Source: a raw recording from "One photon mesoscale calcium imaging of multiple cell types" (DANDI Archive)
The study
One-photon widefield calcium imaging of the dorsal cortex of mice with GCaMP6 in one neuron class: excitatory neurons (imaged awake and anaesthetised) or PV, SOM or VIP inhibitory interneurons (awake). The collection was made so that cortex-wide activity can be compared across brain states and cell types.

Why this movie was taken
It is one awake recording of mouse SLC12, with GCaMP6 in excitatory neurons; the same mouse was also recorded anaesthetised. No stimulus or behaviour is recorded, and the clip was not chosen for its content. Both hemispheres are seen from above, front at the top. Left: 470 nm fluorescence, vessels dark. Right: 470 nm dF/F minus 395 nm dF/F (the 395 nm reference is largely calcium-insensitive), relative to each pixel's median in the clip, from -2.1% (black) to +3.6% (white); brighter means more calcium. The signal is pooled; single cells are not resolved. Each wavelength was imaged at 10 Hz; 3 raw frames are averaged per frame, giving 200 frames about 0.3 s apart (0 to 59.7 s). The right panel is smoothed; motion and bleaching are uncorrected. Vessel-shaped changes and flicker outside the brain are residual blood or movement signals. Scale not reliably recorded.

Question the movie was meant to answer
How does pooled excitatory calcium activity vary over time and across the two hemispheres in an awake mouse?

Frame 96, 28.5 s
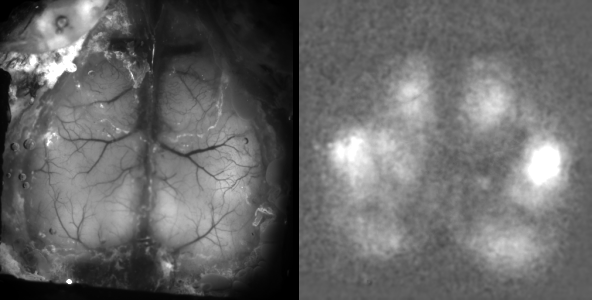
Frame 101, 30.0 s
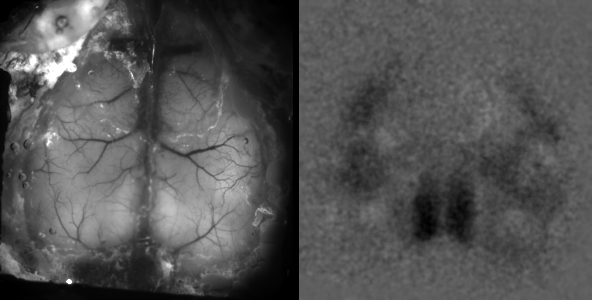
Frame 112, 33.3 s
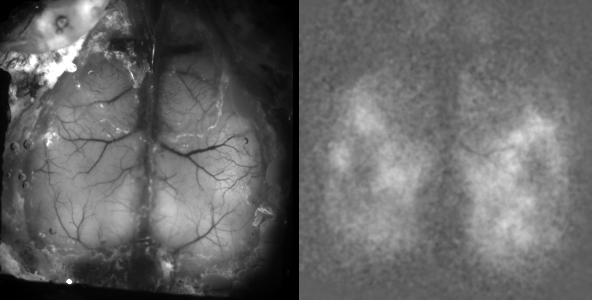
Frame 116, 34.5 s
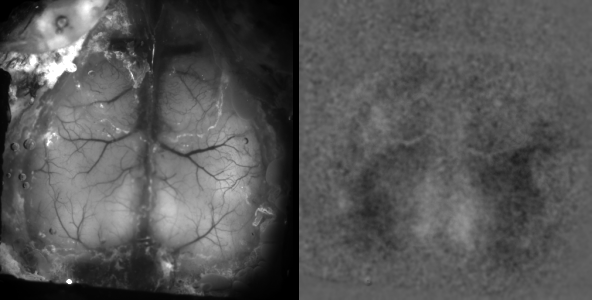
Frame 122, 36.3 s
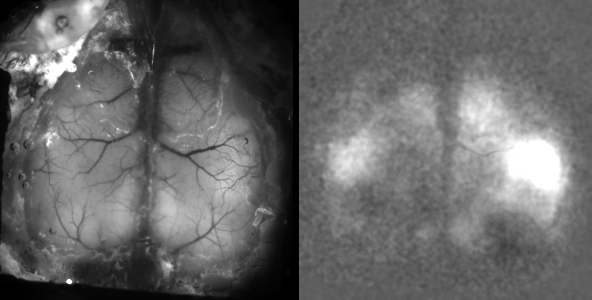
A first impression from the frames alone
Isolated, sharply bordered paired retrosplenial shutdown while the rest of cortex is nearly neutral. Frames: at 30.0 s two mirror-image strips fall close to the display floor with abrupt lateral edges, lateral cortex is only mildly low, and the midline between them darkens less. By 30.6 s the strips have largely recovered. The same territory dips at 16.8, 44.1, 54.3, 56.1 and 59.7 s beside very different patterns: anterolateral arcs, limb foci, a general low and medial-frontal activity. It is also the territory that bursts at 42.6 s. Inference: retrosplenial cortex may receive its own brief inhibitory or disfacilitating event, partly independent of sensorimotor state. Established knowledge: retrosplenial cortex is tightly linked to hippocampus and anterior thalamus, and deactivation around ripples has been reported in other awake mice. Nothing here identifies the cause.

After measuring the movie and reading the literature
Paired retrosplenial dip is real but ordinary
In one awake mouse, two matching strips of rear midline cortex briefly dimmed together while most other areas changed less, and this looks like a low point in that area's usual up-and-down activity rather than a special shutdown.

Retrosplenial cortex lies along the rear midline and is joined to hippocampus and anterior thalamus (established knowledge). The first reader saw two mirror-image strips there darken at 30.0 s while the rest of cortex stayed nearly neutral, and suggested a separate inhibitory or disfacilitating event. Its cause cannot be tested here: there is no hippocampal, behavioural or raw 395 nm record.

The picture is right. At frame 101 the strips fall to -1.71% and -1.54%, while visual, hindlimb and medial motor areas lie between -0.46% and +0.09%; noise inside the strips is about 0.02%. It is the most strip-selective low of 200 frames. The 470 nm panel alone shows it, with almost no implied 395 nm change and no movement. Averaging, smoothing and clipping could blur its timing and depth but not create paired strips; the median baseline means it could be absence of usual activity rather than suppression.

'Shutdown' is too strong. The dip is sixth deepest, few strip pixels reach the floor, and another dip follows at 30.9 s. Similar borders and the paler midline appear when the strips burst, so they outline the area and its vessel.

Is it an event of its own? The strips move together (r 0.96) and are loosely tied to other cortex (0.51); sensorimotor areas explain about 15% of their variance. Partial independence is therefore supported, though neighbouring parietal areas raise the figure to 61%, perhaps by scattered light. Isolated dips and bursts are equally common (16 and 15 of 200 frames). Surrogates with the same spectra and covariance but no discrete events reach the same selectivity (-3.89 against -3.90 observed) and contain more dips (25 against 18). A rebound from the preceding burst was not supported.

One result goes against this reading. In both anaesthetised movies dips exceed surrogates on some counts (SLC12 48 against 39; SLC11 26 against 19; uncorrected), so discrete downward events may occur under anaesthesia. No such excess reaches P<0.05 in the three awake excitatory movies. Surrogates also have little power against one rare event.

Paired dips appear in 3 of 5 other movies: two anaesthetised mice and, weakly, awake SLC02; not in awake SLC13 or SOM10.

The nearest opened paper, PMC11116703, already separates retrosplenial components, most prevalent in deep anaesthesia. Awake retrosplenial voltage falls after ripples (PMC9876570), but calcium signs are mixed there. The dataset record reports nothing on this; no source paper was found.

Verdict: observation confirmed, partial independence supported, special inhibitory event not required; low interest.

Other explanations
1. Discrete inhibitory or disfacilitating retrosplenial event, e.g. ripple-related or a local down state: about 12%. For: highest selectivity in the clip; weak sensorimotor prediction; some dip excess in the two anaesthetised movies; awake aRSC voltage falls after ripples (PMC9876570). Against: no dip excess in the main movie (18 vs about 25; 3 vs 4.6 in the ROI version). No hippocampal or state recording. In that paper calcium has both suppressed and elevated subpopulations, so the pooled sign is uncertain.
2. Rebound after the large sensorimotor burst (frames 96-97): about 5%. For: dip 1.2 s later; mean strip value at that later lag after 10 bursts is negative. Against: it stays inside the random-time range (-0.45, lower bound -0.54), and lag-only prediction has R2 about 0. The strips slightly lead or coincide with sensorimotor activity (r 0.37 at -0.3 s, 0.38 at 0, 0.17 at +0.3 s), which does not suit a follower.
3. Blood-volume, sinus or motion artefact: about 3%. For: the sinus darkens too. Against: sinus weaker, at a similar ratio in dips and bursts, which suits scattered light (inference); present in 470 nm alone, no matching implied 395 nm change, no motion. Raw 395 nm unavailable.

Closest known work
Nearest opened: PMC11116703 (passages), group ICA of widefield calcium in awake and isoflurane mice. Same: retrosplenial cortex separates as its own components, most prevalent in deep anaesthesia and less tied to the global signal when awake. Differs: counts component occurrences; the passages read do not describe an isolated paired dip. Left as new: only this one example frame in one awake mouse.
PMC9876570 (passages opened): awake agranular retrosplenial voltage deactivation after ripples, strongest of the imaged regions. Same place, sign and brief timescale. Differs: ripple-triggered averages, other regions also fall, glutamate rises, calcium is mixed.
PMC7096182 (passages opened): retrosplenial most strongly modulated around ripples in sleep/urethane, deactivation before activation. Differs in state.
PMC7179949 (search abstract only, not opened): region-based decomposition of widefield signals.

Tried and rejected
- Excess of isolated dips over phase-randomised surrogates: none in the main movie, none at P<0.05 in awake SLC02, SLC13 or SOM10; present on some counts in both anaesthetised movies, so not rejected there.
- Rebound after bursts: inside the null range.
- Prediction by sensorimotor activity with lags -2 to +4 frames: low.
- Negative skew: the main strip trace is positively skewed (+0.57); anaesthetised SLC11 strip-minus-rest is negative (-0.34).
- Motion and duplicate frames: none. Haemodynamic event: no match in the implied 395 nm trace.
- Regression including parietal ROIs beside the strips gives R2 0.61. This could mean less independence than I state, but those ROIs share scattered light.
- Processing: 3-frame averaging blurs onset and duration and cannot place two symmetric strips; smoothing (1.5 px) is far smaller than the strips; clipping touches 1.4% of left-strip values. The median baseline and the one-minute excerpt set what counts as a dip, and choosing one striking frame of 200 inflates its apparent rarity.

